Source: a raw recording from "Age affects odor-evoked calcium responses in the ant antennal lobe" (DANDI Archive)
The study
The authors image odour-evoked calcium signals in the antennal lobe of living clonal raider ants (Ooceraea biroi) and ask whether odour coding differs between young, nurse-like ants (about two weeks old) and older, forager-like ants (about two months old). Stimuli are five general odorants, two alarm pheromones or the paraffin oil solvent, with odours at 3% or 48%.

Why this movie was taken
It is one recording of many, not chosen for what it shows. A 15-day-old worker was given 3% propionic acid, a general odorant, triggered from 2.4 to 7.4 s. GCaMP6s in Orco-positive olfactory sensory neurons reports calcium in their axons in the glomeruli. Two-photon, right antennal lobe; up is lateral, right anterior. Top row: mean of 4 planes 25-70 µm deep; bottom row: mean of 4 planes 85-130 µm deep. Left: fluorescence. Right: change from the mean of the first 3 volumes (dark grey none, brighter a rise, black a fall). 40 volumes, 1.21 s apart, 0-47.18 s; 0.385 µm per pixel. Only 8 of 33 planes are used, so some glomeruli are missed. Planes are aligned in x and y only: depth shifts can cause flicker or mottling, and bleaching slow dimming. Contrast differs between rows.

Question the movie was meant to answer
Does calcium in the glomeruli change around the odour stimulus, and if so where, when and in which direction?

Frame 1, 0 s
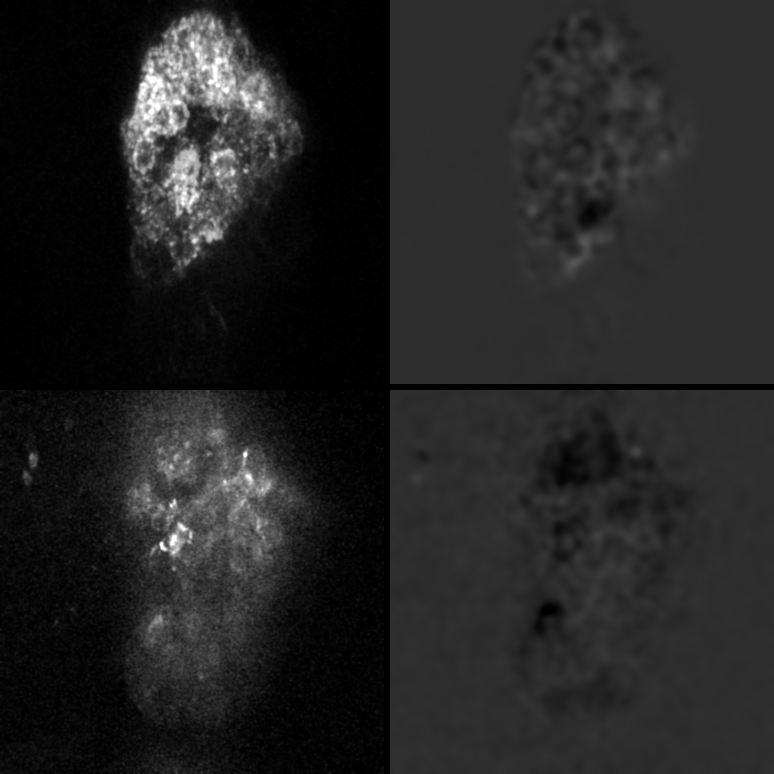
The antennal lobe is the ant's first odour-processing centre. Olfactory sensory neurons send axons here from the antenna; in insects generally, neurons sharing a receptor converge on one glomerulus, where they synapse onto projection neurons and local interneurons. Clonal raider ants have roughly 500 glomeruli. Here GCaMP6s reports calcium only in Orco-positive axons, so the signal is sensory input, not the lobe's output. The test is which glomeruli propionic acid recruits in a young worker. In flies, many acids act mainly through ionotropic receptors that do not need Orco, so a sparse response would be plausible.

The odour has not been triggered yet. The superficial axon terminals already fluoresce, outlining packed, rounded glomeruli; this reflects indicator level and resting calcium together, not necessarily activity. Deeper glomeruli are dimmer and blurrier, probably partly from light scattering.

The change map is not flat. A deep lateral group and one compact deep posterior-medial glomerulus are below the reference, as is a small superficial medial patch with a brighter edge nearby, which suggests tissue shift. This need not be inhibition: the reference includes later volumes, the third falling around odour onset, so spontaneous activity, depth movement or an early response could make this volume look low.

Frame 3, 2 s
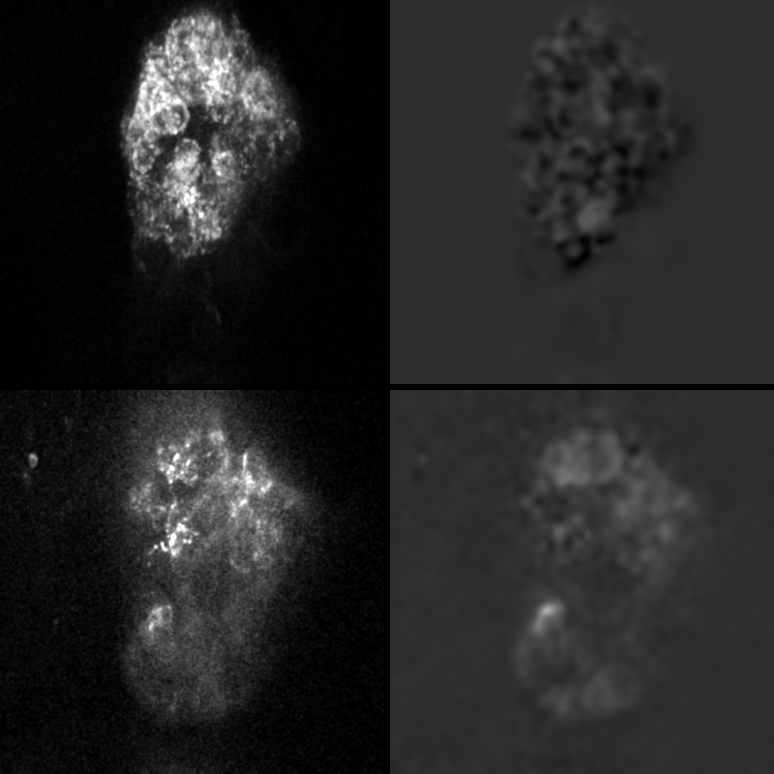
Axon terminals in several deep glomeruli brighten in the volume that begins just as the odour is triggered, but the lobe also appears to move, so this is not yet a clear odour response. The compact posterior-medial glomerulus and the lateral group were low at 0 and 1 s and are now above the reference, with a weaker rise anteriorly. Their earlier dark patches were therefore largely the counterpart of this rise within the shared reference, not inhibition.

Calcium entry into firing sensory axons could do this if odour reached the antenna while the volume was being scanned. However, superficial glomeruli also change outline: one elongated, bright mass now shows a separate rounded glomerulus, the medial margin retracts, and the medial patch and its neighbouring edge swap sign. That favours a depth shift, which could also bring deep glomeruli into the sampled planes. The compact glomerulus is the best candidate for true activation; a rise sustained through the odour would support it.

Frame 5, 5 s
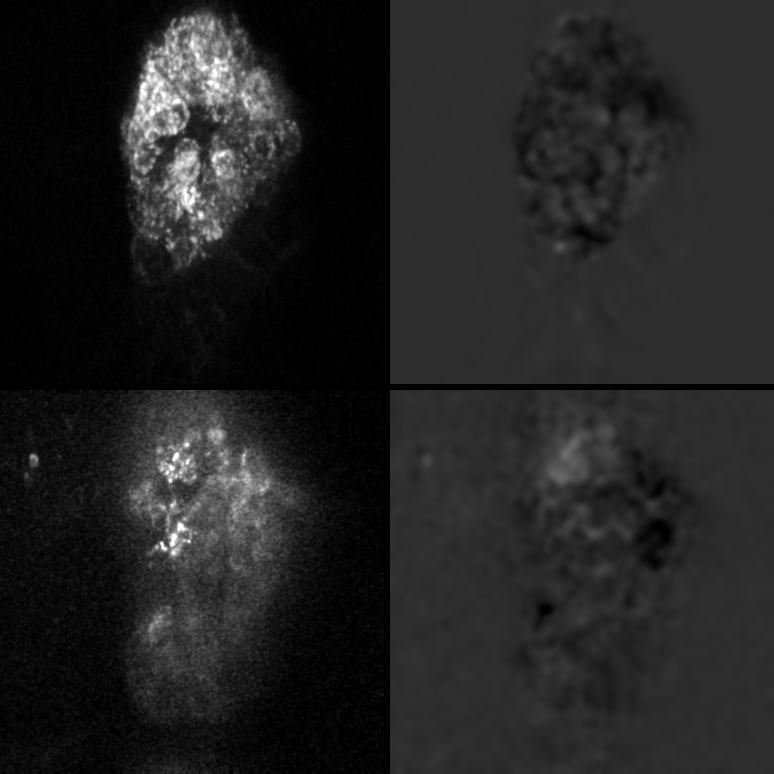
The lateral group of deep glomeruli is now the better candidate for odour-driven input, while the compact posterior-medial glomerulus fails the test set earlier. With odour triggered, axons in the lateral group brighten further by 4 s, then weaken at 5 s but stay above the reference. Calcium entry into a small set of firing Orco-positive axons could produce this, and the early decline, before the odour ends, could be receptor adaptation or presynaptic inhibition. Neither is established, since this group also sat low before the odour.

The compact glomerulus is back near the reference by 4 s and below it at 5 s, so its rise was brief. At 5 s deep anterior glomeruli also drop, just as superficial ring-shaped glomeruli come into view at the anterior and medial margins. That coincidence favours a depth shift over odour-evoked inhibition. Superficial terminals show no coherent activation, only mottling and slight dimming.

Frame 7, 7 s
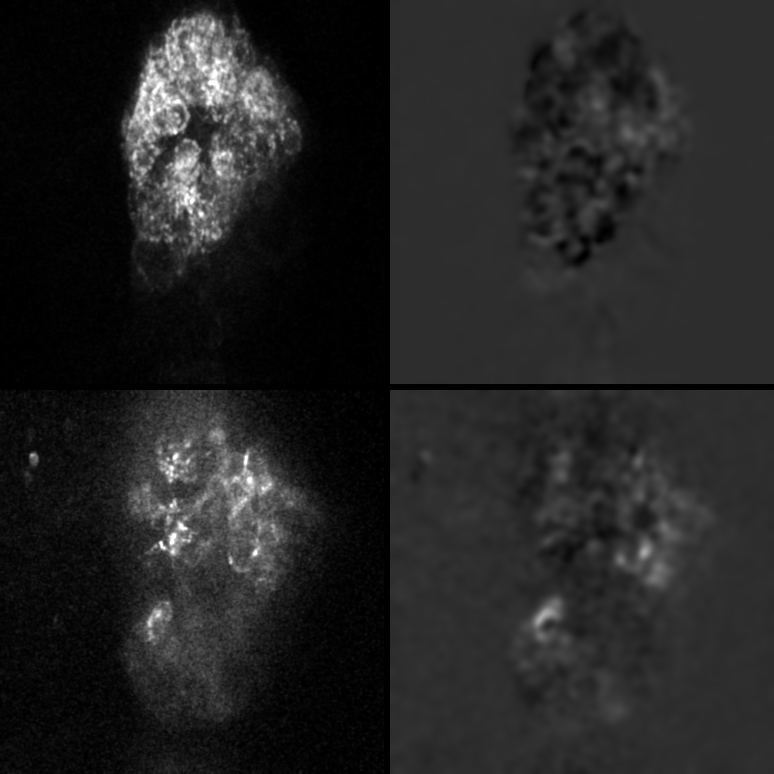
The lateral group of deep glomeruli reaches its strongest rise, about 45%, at 6 s, but loses it so fast that tissue movement probably contributes. A small neighbour on its anterior side rises too. The same puncta brighten in place at 4, 5 and 6 s, and at 6 s the rise covers nearly the whole group, as expected if odour were driving calcium into those Orco-positive axons. By 7 s the group is back at the reference, although the volume begins just before the odour ends. In other neurons, GCaMP6s usually decays over a second or more, so near-complete loss within one volume is suspiciously fast.

Meanwhile the compact posterior-medial glomerulus and the anterior glomeruli brighten, and their rims and axon fibres sharpen. Superficial terminals gain signal along the anterior margin, faint medial fibres visible at 6 s disappear, and superficial anatomy returns close to its 2 s layout. This coordinated exchange favours a depth shift over odour-off activation or inhibition at 7 s. A real lateral response could still lie underneath. The renewed rise at 6 s also weakens my suggestion that the dip at 5 s was adaptation or presynaptic inhibition.

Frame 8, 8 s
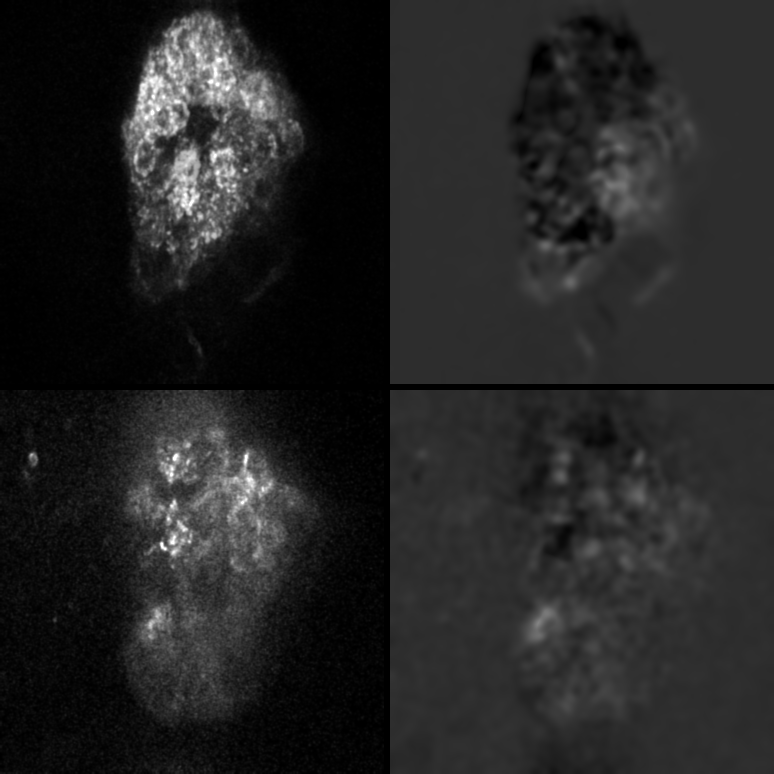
The antennal lobe appears to shift again about a second after the odour command ends, so this volume gives no clear odour-off response. Superficial glomeruli brighten on the anterior-medial side while posterior and lateral ones fall below the reference. Odour-off firing with inhibition elsewhere could do that, but outlines change too: faint glomerular rims and thin fibres, probably axons or tracheal walls, appear beyond the medial edge, and some glomeruli become clearer rings. Calcium can brighten a structure, but this coordinated redrawing points to different tissue entering the planes.

Deep glomeruli agree. The compact posterior-medial one stays above the reference but loses its crisp rim, and the anterior rise seen at 7 s shrinks.

Faint medial fibres are visible again, but in a different arrangement from 6 s, and the superficial anatomy now resembles the volume at 0 s much more than the one at 6 s. The lobe is therefore not back at its 6 s depth, and the lateral deep group's failure to rise again cannot show whether the 6 s rise was sensory input or movement.

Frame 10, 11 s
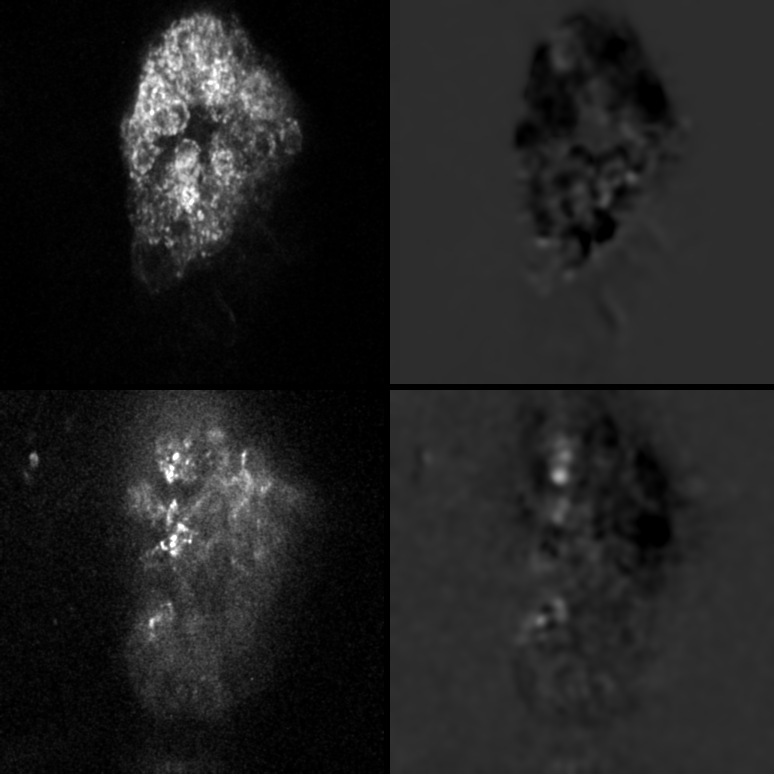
The antennal lobe again seems to move between two depths rather than carry a lasting response to propionic acid. At 10 s the compact posterior-medial glomerulus brightens into a crisp ring and rims sharpen in the deep anterior glomeruli. By 11 s that ring has broken into mixed spots and the anterior group has dropped well below the reference, while puncta in the lateral group brighten. Odour-off inhibition of anterior axons could explain the drop alone. But superficial glomeruli change too: the elongated mass again shows a separate rounded glomerulus, as at 2 s, and the medial fibre at the lobe's edge is redrawn elsewhere.

The lateral change is not a repeat of 4-6 s. Then most of the group rose together; now one or two puncta rise, the strongest by about 75%, while the group as a whole is only about 5% above the reference. Spots crossing the planes probably explain this, and it says little against sensory input during the odour. Lingering odour remains possible. Muscle contraction or haemolymph pumping might move the brain, but neither is visible here.

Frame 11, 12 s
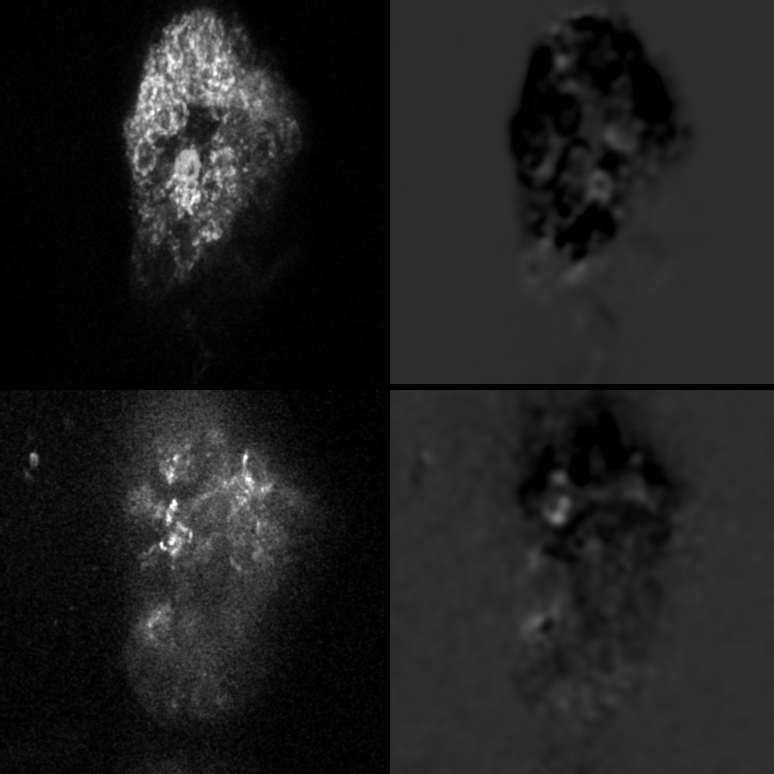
The antennal lobe changes position again about 5 s after the odour command ended, on top of a superficial loss that has been building for several volumes. Superficial axon terminals are now about a fifth dimmer than at the start, most clearly on the posterior-lateral side. Bleaching, or a gradual fall in resting calcium, could supply the slow part. The sudden part comes with redrawn anatomy, which widespread presynaptic inhibition would not cause: the elongated superficial mass becomes a sharper ring, neighbouring rims change, and deep branching fibres, probably axon bundles, stand out more clearly. In the deep layer, the loss spreads to lateral glomeruli while the anterior glomeruli, lowest at 11 s, partly recover.

The lateral group's bright puncta from 11 s fade, and the strongest rise now lies just medial to them. Sequential firing of neighbouring inputs is possible, but a different depth entering the planes is likelier. The compact posterior-medial glomerulus blurs around a dark core. No glomerulus yet shows a steady rise that could be assigned to propionic acid.

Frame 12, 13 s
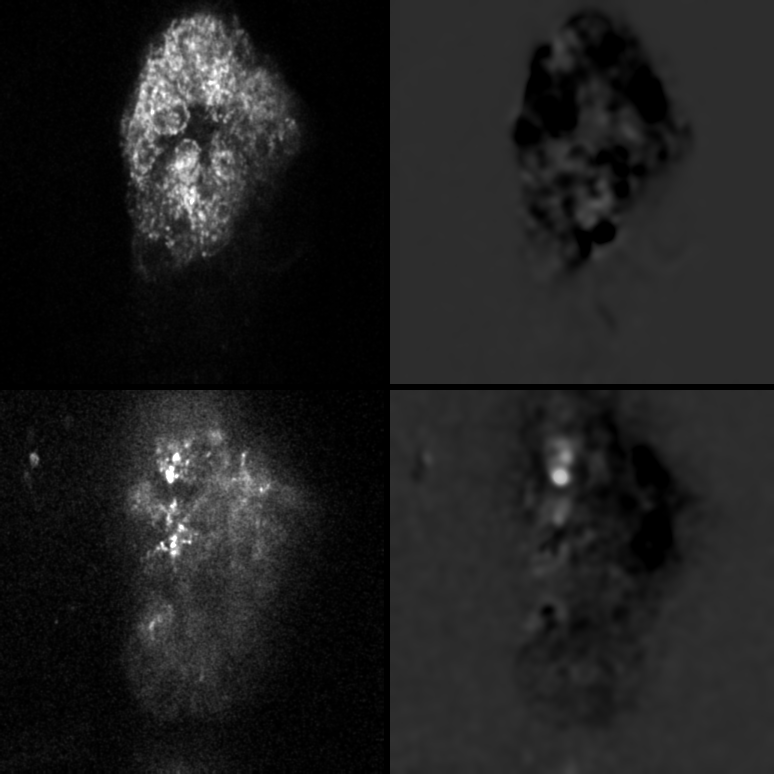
Deep axon terminals at a few spots in the lateral group brighten again about 6 s after the odour command ended, which is hard to tie to propionic acid. The strongest rise, just medial to the group at 12 s, weakens as a compact spot and smaller puncta on its lateral side light up. The group as a whole gains only about 10%, unlike its broad rise at 4 to 6 s. Local calcium entry from spontaneous firing or lingering odour is possible. But anterior deep glomeruli fall well below the reference in the same volume, the same exchange as at 11 s, the branching deep fibres fade, and superficial anatomy returns close to its 2, 7 and 11 s layouts. A recurring depth position explains this set best.

The elongated mass loses its sharp ring and one rounded neighbour becomes clearer, again suggesting different tissue in the planes. Superficial dimming has hardly reversed, although the lobe has moved back, so part of that loss probably is not displacement; bleaching or lower resting calcium could account for it. The compact posterior-medial glomerulus keeps its dark core. A gradual fade of the lateral spot would favour real calcium; abrupt loss would favour movement.

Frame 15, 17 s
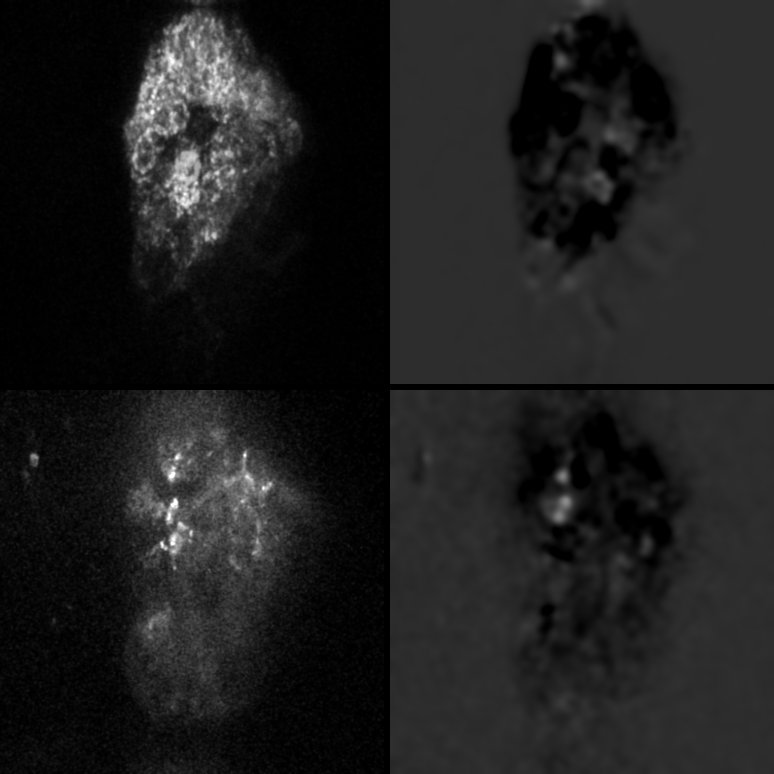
The antennal lobe holds its 13 s position until 15 s, then moves within one volume back to the position seen at 12 s, 8 to 10 s after the odour command ended. No glomerulus shows a clear response to propionic acid. Deep axon terminals in the lateral group follow this: the compact spot holds at 15 s, then loses more than half of its rise at 16 s, leaving it level with its medial neighbour, which is slightly stronger by 17 s. This abrupt loss is the outcome that favours movement over calcium clearing from the axons. Superficial glomeruli at the posterior edge sharpen into rings, their axon-poor centre enlarges and medial glomeruli drop out of the planes. By 17 s the deep branching fibres stand out and the anterior glomeruli partly recover, as at 12 s.

The compact posterior-medial glomerulus is now below the reference, probably because it too has left the planes. Falling axonal calcium could still contribute to these losses. Superficial posterior-lateral terminals dim further, to about 70% of their starting signal, and begin to level off. The anatomy at 16 and 17 s is similar, so the lobe may be settling.

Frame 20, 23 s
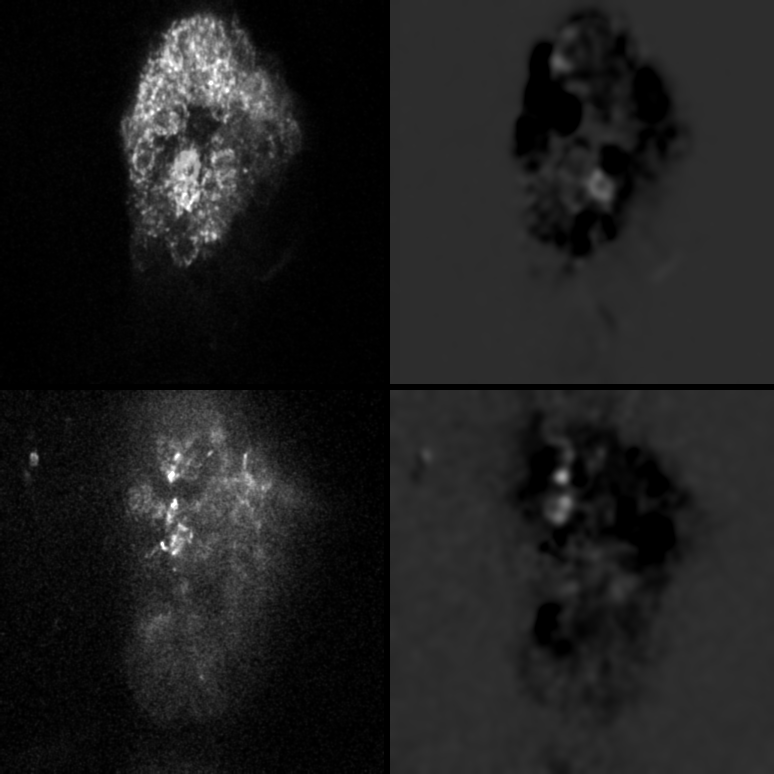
The antennal lobe seems to have settled near a new resting position, with smaller movements around it, and no glomerulus shows a response timed to propionic acid. Deep anterior glomeruli lose most signal at 19 s and partly recover by 22 s. Over the same volumes, the branching fibres fade and only partly return, while the superficial medial margin retracts, uncovering a small ringed glomerulus that is clear again at 23 s. Such paired changes again suggest depth movement rather than waves of presynaptic inhibition.

The two bright spots in the deep lateral group persist throughout, as does a superficial central ring. Lingering calcium in these axons is possible, but sensory input beginning this late would be unusual, and a lasting depth offset is likelier. The lateral spot weakens at 19 s and strengthens by 22 s, in the same direction as the anterior glomeruli, so the lateral-up, anterior-down pairing I stressed at 13 s is not fixed. The compact posterior-medial glomerulus, already below the reference at 15 s, falls further at 18 s and stays there, probably displaced from the planes rather than silenced.

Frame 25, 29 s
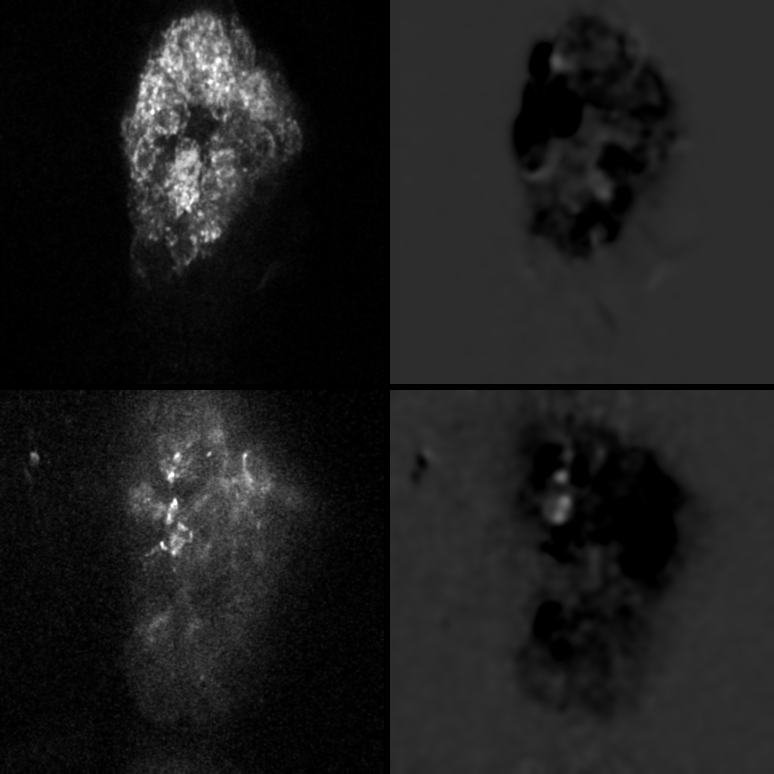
The antennal lobe keeps moving among a few recurring positions, about 16 to 22 s after the odour command ended, with no new response to propionic acid. Deep anterior glomeruli lose signal at 24 to 25 s, partly recover at 27 to 28 s and drop again at 29 s. At 25 and 29 s, superficial anterior glomeruli regain their rims and a faint ring reappears at the medial margin. This exchange between layers fits depth movement better than repeated presynaptic inhibition, especially as an isolated spot outside the lobe also darkens at 24 and 29 s.

The compact posterior-medial glomerulus recovers slightly at 27 s, with most of it still below the reference, then falls again. This partial return supports displacement rather than silencing.

The two deep lateral spots still persist, probably as a lasting depth offset, although the smaller one varies. The superficial central ring fades to a weak patch; slow calcium clearance is possible, but its outline changes with the surrounding tissue.

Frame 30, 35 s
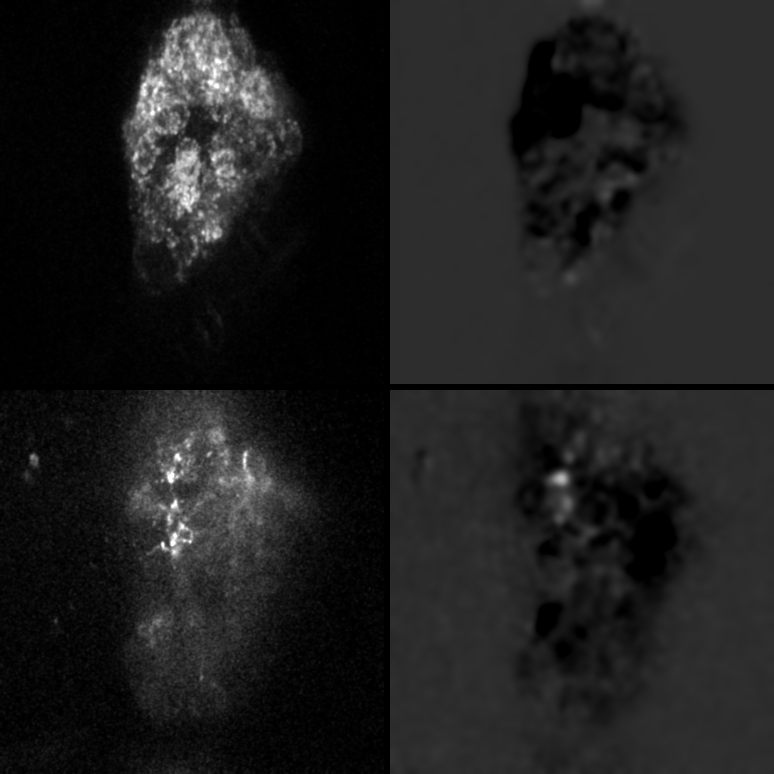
The antennal lobe settles into a slightly different position, 22 to 28 s after the odour command ended, and still no glomerulus responds in time with propionic acid. The broad loss in deep anterior glomeruli shrinks within two volumes to a smaller core, then largely holds. Branching fibres stand out most at 31 s, when that loss is least, so the pairing that suggested depth movement recurs.

The two deep lateral spots gradually trade rank: the medial one dims while its smaller lateral neighbour becomes the strongest rise by 33 s. Calcium clearing from one set of axons and rising in another could do this. However, rims of nearby lateral glomeruli become clearer over the same volumes, a superficial glomerulus at the lobe's centre is redrawn as a ring by 35 s, and faint fibres change position beyond the medial edge. Slow tissue drift therefore remains likelier. The compact posterior-medial glomerulus stays low, and superficial posterior-lateral terminals have not recovered.

